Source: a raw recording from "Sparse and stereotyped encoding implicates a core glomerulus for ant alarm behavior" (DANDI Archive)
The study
The authors image odour-evoked calcium signals in the antennal lobe, the brain's first smell centre, of living ants given alarm pheromones, general odorants or paraffin oil (negative control). They ask how alarm pheromones are represented across glomeruli and how alike this is between individuals.

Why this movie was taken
It is one of many recordings across odours, concentrations and ants, not chosen for what it shows. A worker 92-99 days into adulthood expresses GCaMP6s in olfactory sensory neurons (ObirOrco-QF2, 15xQUAS-GCaMP6s; also ie1-DsRed); their axons end in glomeruli, which brighten as calcium rises. The alarm pheromone 4-methyl-3-heptanol (48%) is given from 2.3 to 7.3 s. Right antennal lobe, two-photon; up is lateral, right is anterior, but the picture may be rotated or mirrored. Left: fluorescence. Right: rise over the first two volumes, black 0% or less, white +150%; falls are not shown, and movement or depth drift can cause speckle, patches or bright edges. Maximum projection of 8 of 33 planes (35-140 µm deep), so depth is lost; sideways movement corrected, bleaching not. 40 volumes, about 1.2 s apart, 0 to 47.18 s; 0.385 µm per pixel.

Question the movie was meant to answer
Does calcium change in the antennal lobe when this odour is given, and if so where, when and for how long?

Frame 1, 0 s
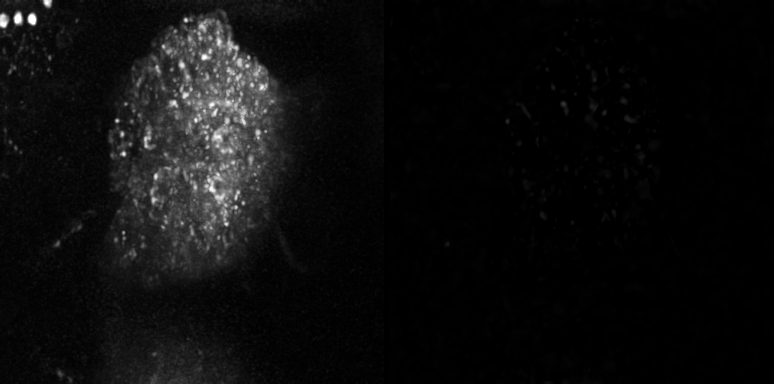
The antennal lobe is resting before the odour arrives, its sensory axons lit only by GCaMP6s at baseline calcium. Olfactory sensory neurons run from the antenna into this lobe and end in glomeruli, where they synapse onto projection neurons and local interneurons. In insects generally, neurons sharing a receptor converge on the same glomerulus, so an odour's identity becomes a pattern of active glomeruli; ants have hundreds. When an odorant opens Orco-containing receptor channels, spikes reach the terminals, voltage-gated calcium channels open, and GCaMP6s should brighten. Because the reporter is in the sensory neurons, the movie reads the lobe's input rather than the output of its projection neurons.

The labelled axons fill an oval neuropil packed with fine puncta, probably terminal swellings and axon bundles, and in places they outline rounded, ring-like units that are probably glomeruli with denser innervation at their rims. Uneven brightness here need not mean uneven activity, since axon density and reporter level also set it. The rise map is almost empty, as expected for a volume that helps define the baseline, so its faint specks are best read as noise or slight movement. From 2.3 s, 4-methyl-3-heptanol tests whether this alarm signal recruits a few glomeruli or many.

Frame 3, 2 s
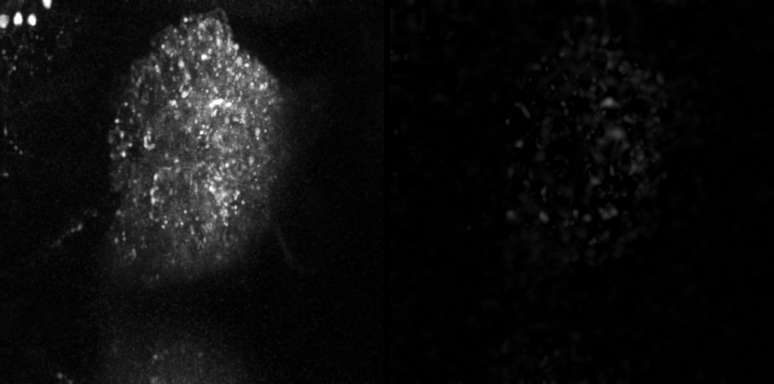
The sensory axons show no recognisable odour response yet, and the odour has only just been switched on. The valve opens at 2.3 s and this volume begins at about 2.4 s, so vapour still has to reach the antenna and spikes still have to travel to the lobe before terminals can load with calcium. The rise map has gained weak specks throughout the neuropil, with two stronger spots in the middle of the lobe toward its anterior side, one matching a short arc of newly bright puncta and the other more diffuse.

The specks more probably come from a small tissue shift than from calcium. The puncta change shape more between these two volumes than between the previous two, and around the arc the whole neighbourhood rearranges along with it, whereas odour input should brighten single territories among unchanged neighbours. This is also the first volume outside the baseline, so more scatter is expected. Sustained growth at one spot among stable surroundings would favour odour-driven input.

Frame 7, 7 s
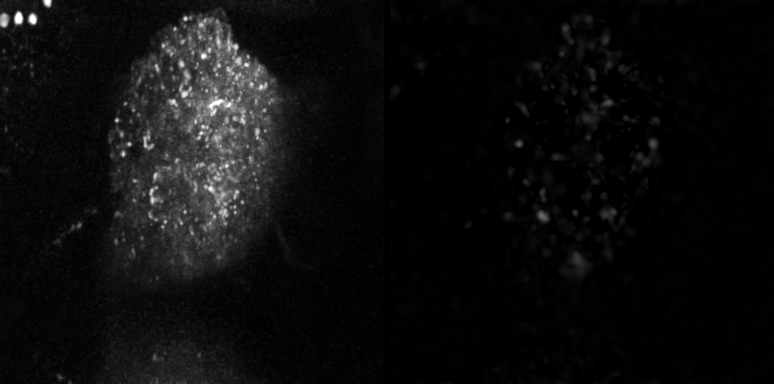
The sensory axons show no broad, shared calcium rise although the alarm pheromone has been on for nearly the whole interval, but a few sites now begin to brighten. The two earlier candidates weaken: the arc of puncta stays raised to about 5 s and then dims, while the diffuse patch beside it fades by 6 s as another appears closer to the arc. Terminals driven by steady odour would more likely hold or build their signal in one place.

Two new sites look more like odour input. A hazy patch emerges at the medial margin by 6-7 s, perhaps one glomerulus filling with calcium. At the anterior margin a compact spot with a faint tail, flat until 6 s, rises by roughly a quarter in the single volume at 7 s while the puncta around it keep their arrangement. The same two places brighten at nearly the same delay in two other trials of this ant with this odour, so chance displacement is a poor explanation. A start this late is also usual: in this preparation responses are typically not detected in the first five volumes (PMC11265976).

A compact posterior-medial spot strengthens too, but it first rose with the tissue shift at 2 s, so it is more suspect. Patches outside the lobe from 6 s show that some movement continues. Responsive glomeruli could also lie in planes not shown.

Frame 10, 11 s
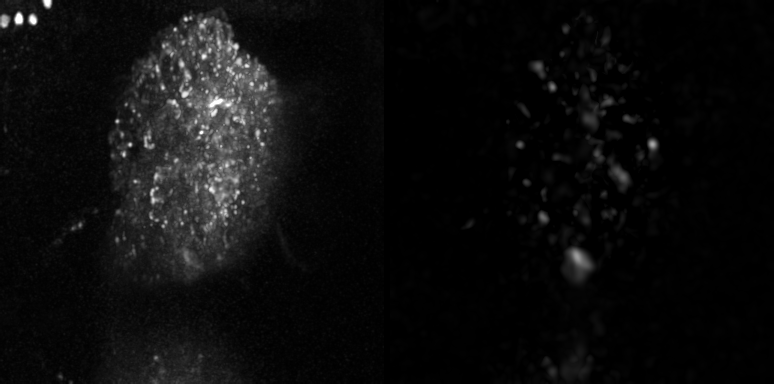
The sensory axons are now loading calcium in one glomerulus-sized territory at the medial margin, the clearest candidate for odour-driven input. The hazy patch noted there brightens sharply by 8 s, climbs further by 10 s and then nearly levels off at about 60% above baseline, holding its position and compact outline, about 12-15 µm across. It is now visible in the raw fluorescence too, which fits many terminals of one receptor type rising together.

The anterior-margin spot climbs alongside it, to nearly 60% by 11 s, and stays only about 5 µm wide: perhaps the visible part of a small glomerulus, or a few axon swellings. A third, weaker territory on the anterior-medial side appears around 8 s and strengthens to 11 s, perhaps a slower or less sensitive glomerulus; it brightens with a similar delay in another trial of this ant at the same concentration. The posterior-medial spot flickers without growing, so it is no longer a convincing candidate.

Most of these rises follow valve closure at 7.3 s. Lingering vapour, continued firing and slow GCaMP6s kinetics could all contribute. A faint patch medial to the lobe also grows from about 8-10 s. It does so, more weakly, in the other trials as well, so it may be weak odour-driven signal rather than drift, but its identity is unclear. Most of the neuropil does not brighten, favouring sparse recruitment.

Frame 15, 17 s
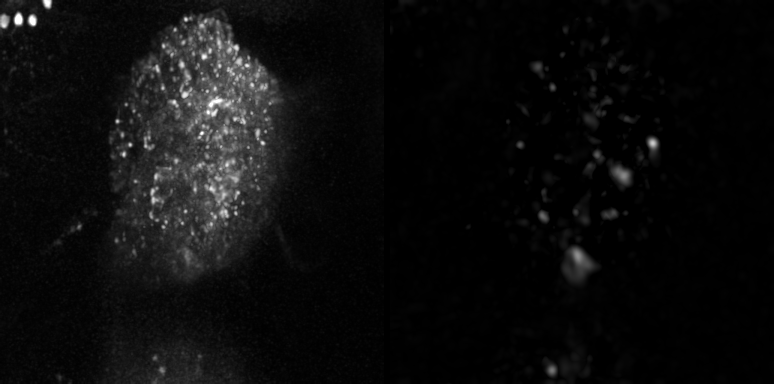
The sensory terminals of the medial-margin glomerulus stay loaded with calcium almost 10 s after the valve closed: its rise dims only slightly, in the same place. GCaMP6s usually decays over a second or two, so slow sensor kinetics alone are unlikely to explain this. Vapour lingering at the antenna after such a concentrated puff, or receptor neurons that keep firing, would fit better.

The anterior-margin spot keeps climbing, from nearly 60% to about 75% above baseline, in one place and without a jump. Its start late in the pulse and its steady growth suit odour-driven input to a small site better than puncta displaced by movement. Its axons may be driven by more sensitive receptors that still respond to thinning vapour.

The anterior-medial territory also keeps strengthening, mostly from 13 to 16 s, and fills into a compact patch, probably a glomerulus recruited more slowly. Drift could distort its course, but in another trial of this ant at the same concentration this territory again lags the medial margin and rises to a later, weaker maximum.

Faint structures appear posterior to the lobe at 13 s and then fade, so depth did shift a little. Most of the neuropil remains unrecruited, so input is confined to a few territories.

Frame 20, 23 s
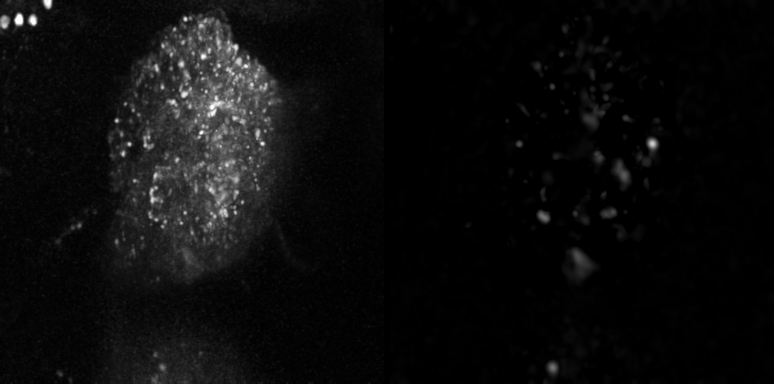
The sensory terminals of the medial-margin glomerulus are slowly clearing their calcium: their rise fades step by step to roughly half its peak while the outline stays put, and a clear remnant persists about 16 s after valve closure. A gradual decline in one fixed territory fits receptor neurons firing less as vapour clears or as they adapt, with calcium extrusion overtaking entry. Bleaching could add a little to the fall.

The anterior-margin spot is still loading while the medial glomerulus empties. It reaches its highest level, nearly 90% above baseline, at about 22 s and only then eases. The two inputs therefore share a start but not an end, as expected if their receptors differ in sensitivity or adaptation and vapour thins slowly.

The anterior-medial territory stays strong to about 21-22 s while becoming elongated, then drops sharply at 23 s. If it is a separate glomerulus, its input outlasted the first one's peak. However, the posterior-medial spot and a hazy patch in the middle of the lobe brighten in that same volume, so a small depth shift may explain part of the drop. No new glomerulus is convincingly recruited.

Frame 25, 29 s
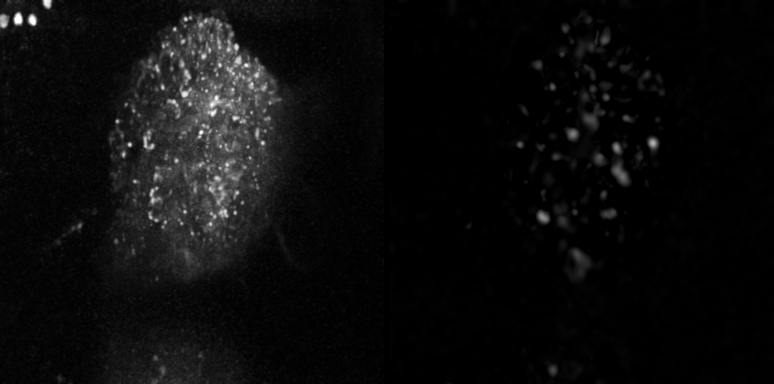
The sensory terminals of the medial-margin glomerulus keep clearing calcium, but slowly: their rise fades a little further, mostly by 27 s, and a weak remnant with a dim pocket inside it still marks the same territory almost 22 s after valve closure. That long tail fits a few receptor neurons still firing on residual vapour, though a baseline shift from drift could now contribute.

The anterior-margin spot has turned from loading to clearing, easing to about 65% above baseline. The anterior-medial territory partly rebounds by 24 s and then holds near 60% of its earlier maximum, so the lowest point at 23 s was a brief fluctuation, probably depth-related, on top of a real step down. That is compatible with a response past its peak, although the uneven course leaves some doubt.

Two compact spots, roughly 5 µm across, join late: one just lateral to that territory from 24-25 s, another mid-lobe abruptly at 28 s. They are smaller than the responding glomerulus and start about 17-20 s after the valve closed, so pheromone recruitment is unlikely. The mid-lobe one brightens abruptly while the puncta around it change little more than usual and then begins to dim, which suits spontaneous calcium entry in a few axons at least as well as puncta moving into the imaged planes.

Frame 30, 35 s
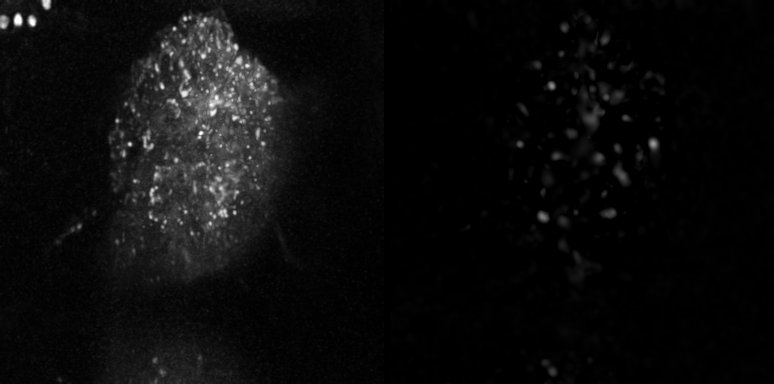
The sensory terminals of the medial-margin glomerulus have nearly returned to resting calcium: their compact rise breaks up and fades through 34 s, leaving only a thin, irregular trace about 28 s after valve closure. The fall still occurs in the same territory, so the simplest reading remains one odour-driven input that built up within seconds and took over 20 s to clear, probably as vapour dispersed and receptor neurons stopped firing.

The anterior-margin spot declines too, but lags: it still stands roughly 50% above baseline. The anterior-medial territory weakens further in uneven steps. Bleaching removes only about 2% of the raw signal over these seconds, too little to explain either fall, so calcium clearance is the better reading for the anterior margin and a likely one for the anterior-medial territory, where drift adds scatter. The two late compact spots fade over the same period, as brief local calcium events would. The posterior-medial spot, by contrast, fluctuates without declining, more like displaced puncta.

A hazy patch in the anterolateral lobe swells to 34 s and shrinks by 35 s. With no odour being delivered, this is more likely drift or spontaneous fluctuation than new recruitment.

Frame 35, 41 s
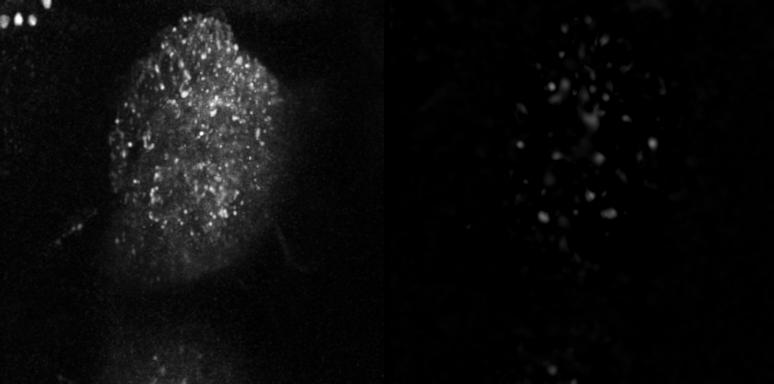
The sensory terminals of the medial-margin glomerulus are now back near resting calcium. Their broken remnant fades through 38-39 s, leaving almost no rise by 41 s, some 34 s after the valve closed. One compact input has therefore filled, peaked and emptied in place, as expected if vapour clears slowly and its receptor neurons fall silent.

The elongated anterior-medial territory also sinks, with a partial rebound at 39 s, to a faint trace at 41 s. Its loss suits a slower glomerulus emptying, though the uneven course and wider dimming of the map at 41 s mean depth drift contributes. The anterior-margin spot keeps declining more slowly, to about 40% above baseline, so its axons are the last of the three to clear. The posterior-medial spot remains without such a decline, more like displaced structure.

A curved patch appears abruptly in the posterolateral lobe at 36 s, beside an already raised spot, then stays and weakens. Another small spot appears mid-medially at 41 s. In both cases the neighbouring puncta change no more than usual, so spontaneous activity in a few axons is a reasonable guess, with shifted axon structures not excluded. With the odour long off, pheromone recruitment is unlikely.

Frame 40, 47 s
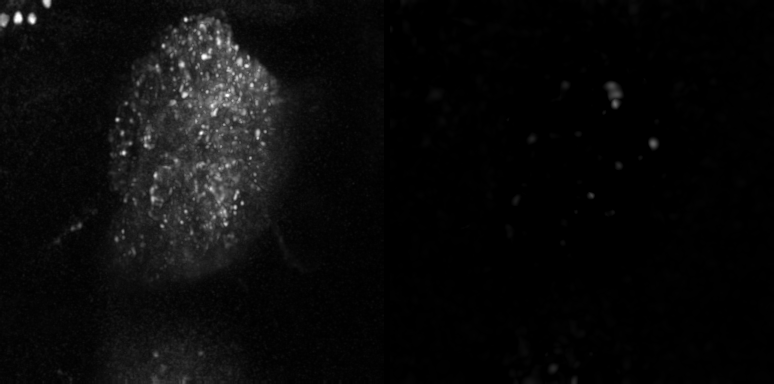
The sensory terminals of the medial-margin glomerulus stay near resting calcium, with no second rise up to almost 40 s after valve closure. Its slow fill and emptying therefore look like one episode of input.

Many raised sites elsewhere dim together at about 42 s, hold or recover partly, and then mostly vanish in the last volume, including the posterior-medial spot and the curved posterolateral patch. Unrelated glomeruli would hardly clear calcium in the same second. In that volume the lobe also looks more like its opening state than at any time for nearly 30 s, so the tissue probably slipped back toward its starting depth. Sites that rose with the shift at 2 s and disappear now, such as the posterior-medial spot, were most likely displaced axon structures. The anterior-margin spot survives this return, still about 30% above baseline, as real calcium in its axons should.

A bright spot appears in the anterolateral lobe at 45 s, and a hazier patch beside it grows through 47 s. Starting before the abrupt shift, it could be spontaneous activity, but drift is also possible and so late a pheromone response is unlikely.

In these planes, the best-supported response is sparse: a medial-margin glomerulus and a compact anterior-margin site, both delayed and long-lasting, with the anterior-medial territory a probable slower third.

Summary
Olfactory sensory neurons carry odour signals from the antenna to glomeruli, where calcium entering their terminals brightens GCaMP6s. The movie therefore reads the lobe's input, not its projection-neuron output. At 0 s the axons rest at baseline. With 4-methyl-3-heptanol on from 2.3 to 7.3 s, most of the neuropil shows no shared rise. One territory at the medial margin, about 12-15 µm across and probably a glomerulus, begins to load calcium at 6-7 s, brightens sharply by 8 s and plateaus from about 10 to 16 s at roughly 60% above baseline. It falls to half by 23-26 s and is near rest by 41 s, without a second rise. A compact anterior-margin site, about 5 µm wide, switches on at 7 s, climbs until about 22 s to nearly 90%, and is still about 30% up at 47 s. An anterior-medial territory rises from 8 s, peaks near 22 s and fades unevenly by 41 s. Lingering vapour or continued firing probably prolongs these inputs. Many other small spots probably reflect axon structures displaced by a tissue shift at 2 s, since most vanish together at 47 s when the tissue apparently slips back. A few that appear abruptly after 24 s may be spontaneous activity.

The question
Answered in part. Calcium very probably rises at two places, the medial-margin glomerulus and the anterior-margin site, both starting late in the odour pulse and peaking after it. The first lasts roughly 30 s, the second at least 40 s. Both recur at the same places and delays in two other trials of this ant with this odour, and are weaker at 12% than at 48%. A third input, anterior-medial, is probable: it recurs in the other 48% trial and is nearly absent at 12%. Broad recruitment is not seen, in line with the sparse alarm-pheromone responses, confined to a few glomeruli, reported in this ant (PMC11265976). Without a paraffin oil comparison, a response to the air puff itself is not excluded, and these trials cannot prove odour specificity. Only 8 of 33 planes are shown and decreases are hidden, so other responding or suppressed glomeruli could be missed.

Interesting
1. Both margin inputs hold calcium long after valve closure, and the anterior one is still climbing while the medial one empties. Persistent input could prolong alarm, or vapour may simply linger and be read by receptors of different sensitivity. I am fairly confident of the persistence and the different endings, not of their cause. Measuring vapour with a photoionisation detector, recording from the antenna and testing several concentrations would separate these.

2. The anterior-medial territory climbs later than the medial one, and in the same ant it hardly responds at 12%. A less sensitive receptor could recruit its glomerulus only at high concentration, so the number of active glomeruli might signal how strong the alarm is. Confidence is moderate for the response, low for the idea, because there is one 12% trial and drift blurs the time course. Randomised concentration series with paraffin oil trials, and depth registration across all 33 planes, would test it.

3. The medial-margin territory's rise has a dim pocket inside it by 23-29 s. Sensory terminals may concentrate at the glomerular rim, or some terminals may clear calcium sooner. Confidence is low, because a projection loses depth and weak signals are noisy. Single-plane, faster imaging, followed by staining sensory axons and synapses in the same lobe, could distinguish these.

